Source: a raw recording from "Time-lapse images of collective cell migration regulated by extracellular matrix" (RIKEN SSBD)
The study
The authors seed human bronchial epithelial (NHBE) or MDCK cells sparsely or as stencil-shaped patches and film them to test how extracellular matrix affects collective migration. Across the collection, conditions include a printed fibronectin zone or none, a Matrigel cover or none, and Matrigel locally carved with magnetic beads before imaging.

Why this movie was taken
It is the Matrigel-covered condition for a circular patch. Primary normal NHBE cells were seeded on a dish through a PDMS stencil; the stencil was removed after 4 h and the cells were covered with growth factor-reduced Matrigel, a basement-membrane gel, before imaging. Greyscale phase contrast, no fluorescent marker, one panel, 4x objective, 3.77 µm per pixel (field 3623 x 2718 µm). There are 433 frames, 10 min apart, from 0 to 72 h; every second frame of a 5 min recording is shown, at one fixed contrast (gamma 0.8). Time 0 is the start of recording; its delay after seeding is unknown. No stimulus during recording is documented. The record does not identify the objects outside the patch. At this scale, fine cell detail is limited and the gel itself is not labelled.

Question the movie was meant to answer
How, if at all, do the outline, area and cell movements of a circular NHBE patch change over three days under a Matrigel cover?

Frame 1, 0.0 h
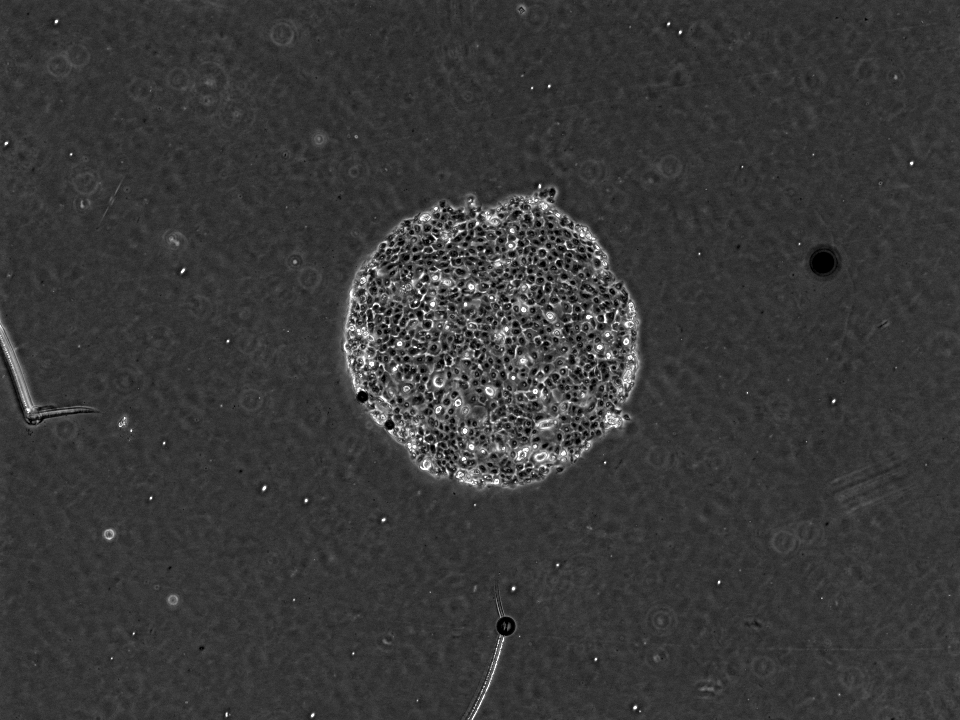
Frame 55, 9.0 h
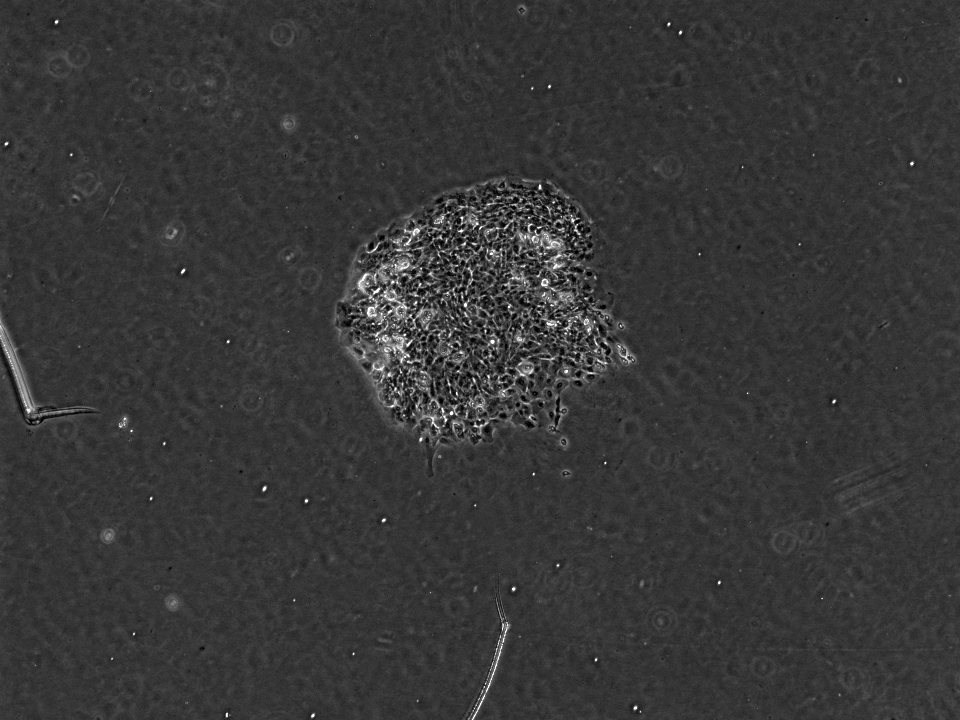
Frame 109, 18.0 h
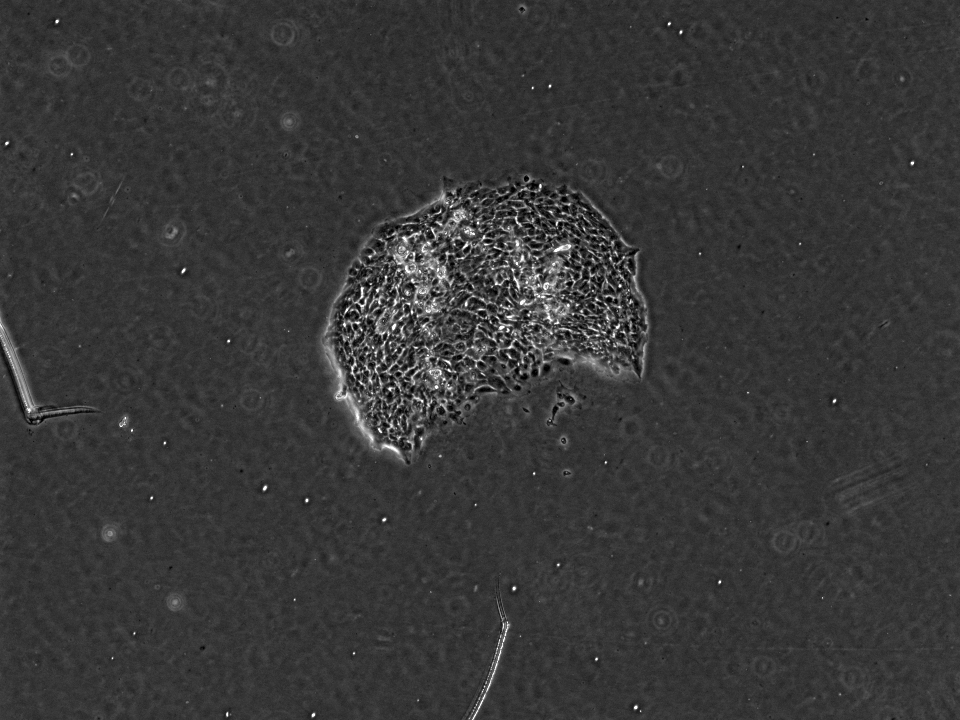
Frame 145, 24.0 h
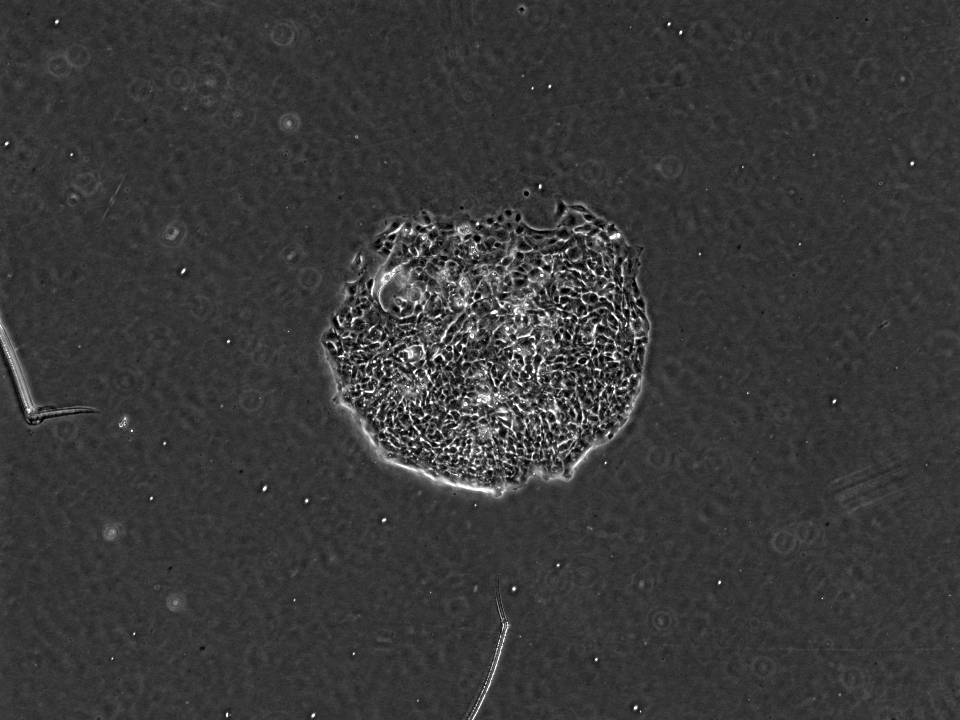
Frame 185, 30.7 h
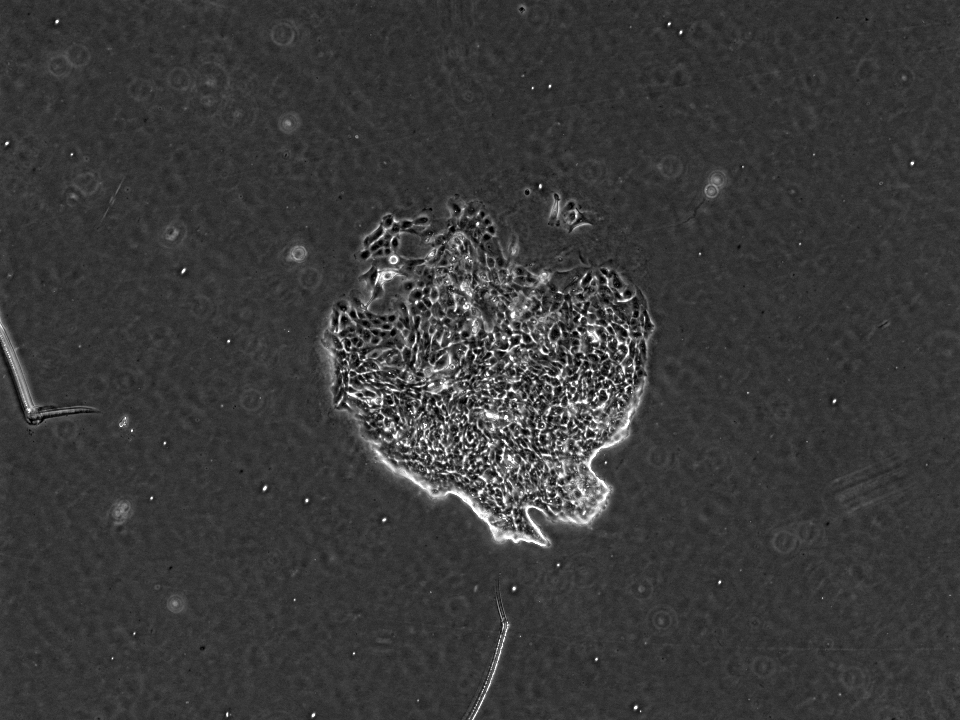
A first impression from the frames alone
Fronts refill old ground smoothly, then finger on reaching the limit of their earlier footprint. Seen: the lower front refills its vacated notch as a broad arc. It reaches roughly its original position at about 24 h, then forms cusps and lobes within 1-2 h. About a day later the upper front returns to nearly the same limit it held at about 6-16 h. It is smooth and bright there at about 45 h, gains little until about 47.7 h, then breaks into a pointed apex and a shoulder lobe. Area is also nearly flat at 43-50 h. The notes give about 380 µm in 6 h for refilling the notch, against about 160-200 µm in 6.7 h beyond the old limit. Known: epithelial cells deposit matrix, and migrating cells can follow their own footprints. Inference: ground already visited may be easier to enter because of deposited matrix or a cavity left in the gel, so fingering could mark the change to untouched gel. Two crossings in one island could be coincidence.

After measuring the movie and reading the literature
Gel-covered cell patch pauses at earlier outline
In one patch of airway cells under gel, two of three large returns to abandoned ground slowed at the outline reached earlier and bulged into new gel only afterwards; the third slowed and fingered while still on old ground, so fingers do not reliably mark untouched gel.

The general rule comes out against the reader. In one island, 2 of 3 large returns to abandoned ground pause at the earlier limit and bulge beyond it; the third slows and fingers on old ground. By 20-degree sectors, sharp tips sat on old ground before arrival in 18 of 24 re-entries and appeared on new ground within 6 h in only 6. No replicate, uncovered control, gel label or matrix stain was available, so cause is untested.

What is seen: the patch shrinks from 0.99 to 0.79 mm2 by 10 h, leaves and refills its bottom, then its top, and reaches 2.06 mm2 at 72 h. The lower front moved from 337 um inside its limit at 18 h to 10 um outside at 24 h, braking from 83-98 um/h to 11 and then 4 um/h; cusps at 24.5 h became lobes. The upper front arrived at 43-44 h, gained 17 um by 47 h, then made a broad apex and shoulder. Its braking was small, 15-19 to 7.5 to 4 um/h, and it had been ragged until about 43 h. Its edge at 44 h reproduced an outline held before 20 h, to 8 um rms against 11 for an arc, at three segmentation thresholds. That outline lay 86 um beyond the seeded edge, so this pause is not just the stencil edge; the lower one may be.

The third return, at 58-72 h, ran over a strip held at about 24-40 h. It moved at 4-11 um/h and made bright-rimmed fingers; 1% of sharp-tip samples lay on new ground. With curvature matched, advancing edges are modestly faster deep inside old ground in 5 of 5 bins, yet a larger fraction of edge advances on new ground, also in 5 of 5. Crowding, gap shape and gel re-closing remain open.

The source paper, apparently on this very movie, already says that cells return to the original geometry 'as if they had a memory', meet a resistance at the gel boundary, carve fibronectin-lined tunnels and prefer trodden paths; it names interface instability. Single MDCK cells turning at the edge of visited ground are published (PMC8257581). What is left is a measured pause at an earlier outline and one contrary return. A single focal plane hides layering, and the reader's excerpt, ending at frame 320, hid the counterexample.

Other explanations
1. Original cast edge, not the later footprint. FOR: lower limit averages 12 um beyond the seeded edge, so the two cannot be separated there. AGAINST: upper limit averages 86 um beyond it. About 0.3 for the lower event.
2. Geometry: concave gaps close fast and slow when the disc is complete. FOR: the lower edge fits an arc as well as the old outline (14.6 against 14.2 um rms at 24.2 h). AGAINST: upper edge fits the old outline better; a modest speed difference survives curvature matching. About 0.3 as contributor.
3. Crowding: fingers form where cells press, whatever the ground. FOR: fingers on old ground at 58-72 h. AGAINST: does not alone predict an irregular earlier outline. About 0.4 as contributor; density was not measured.
4. Fading or dose-dependent memory. FOR: the strip had been held a median 9.5 h and vacant 24.8 h, against 7.3 and 13.5 h for the lower notch. AGAINST: prior occupation is no lower than in the notch; part of the upper gap was vacant 24 h (90th percentile); n=1. About 0.15.
5. Segmentation, optics or excerpting. Three thresholds agree; halos cannot make a 350 um refill. A single plane hides cell layering, and the outermost radial edge misses undercut lobes and, with a 5-frame median, brief changes; the pauses last hours. Excerpting did matter: stopping at frame 320 hid the contrary return. <0.05 for the two pauses.

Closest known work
Nearest: PMC8239002 (opened), apparently the same movie and the same footprint, carving and resistance argument; it lacks, in the parts read, the edge-speed measurement, the outline match and the contrary third return.
PMC8257581 (opened, keyword passages): single MDCK, Caco2 and RPE1 cells on printed tracks move persistently in visited ground, reverse at its edge and extend it by small overshoots; deposited fibronectin and laminin shown. Same logic; differs as single cells, no gel cover, no fingers.
PMC12527913 (abstract only): edge curvature sets closure mode; bears on rival 2.
PMC6304124 (abstract only): theory of fingering at the border of a growing active droplet in passive tissue; no earlier footprint.
Left as new: only descriptive numbers from one island.

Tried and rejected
General rule 'smooth on old, fingers on new': fails on 20-degree sectors (18 of 24 with tips on old ground before arrival, 6 of 24 with tips on new ground after). Sectors are not independent and notch corners count as tips, so this is a coarse count.
Pooled speed by depth inside the footprint: 19 um/h on new ground, 12 at the limit, 17, 21 and 30 at increasing depth among advancing edges; mixes time, gap shape and loose cells. In a check, with all edges included, the median was 3.8 um/h at every depth beyond 6 um, i.e. no dependence.
Pooled sinuosity runs against the claim: 1.26-1.30 deep on old ground, 1.11 on new.
Lower outline match: r 0.32-0.35 at 23.3-23.8 h (null p 0.14-0.21), 0.36-0.48 at 24.2-25 h (null p 0-0.025); inconclusive because the match is no better than an arc.
Smooth entry to new ground: sectors at 100-260 deg gained 114-187 um over 72 h without forming long lobes, though some had short cusps.
At 13-15 h cusps form at both upper shoulders as the sheet presses on its limit; they shrink later and are not counted among the three large returns.
Masks pick up debris (streak about 24 h, fibre about 34 h), affecting isolated angles.

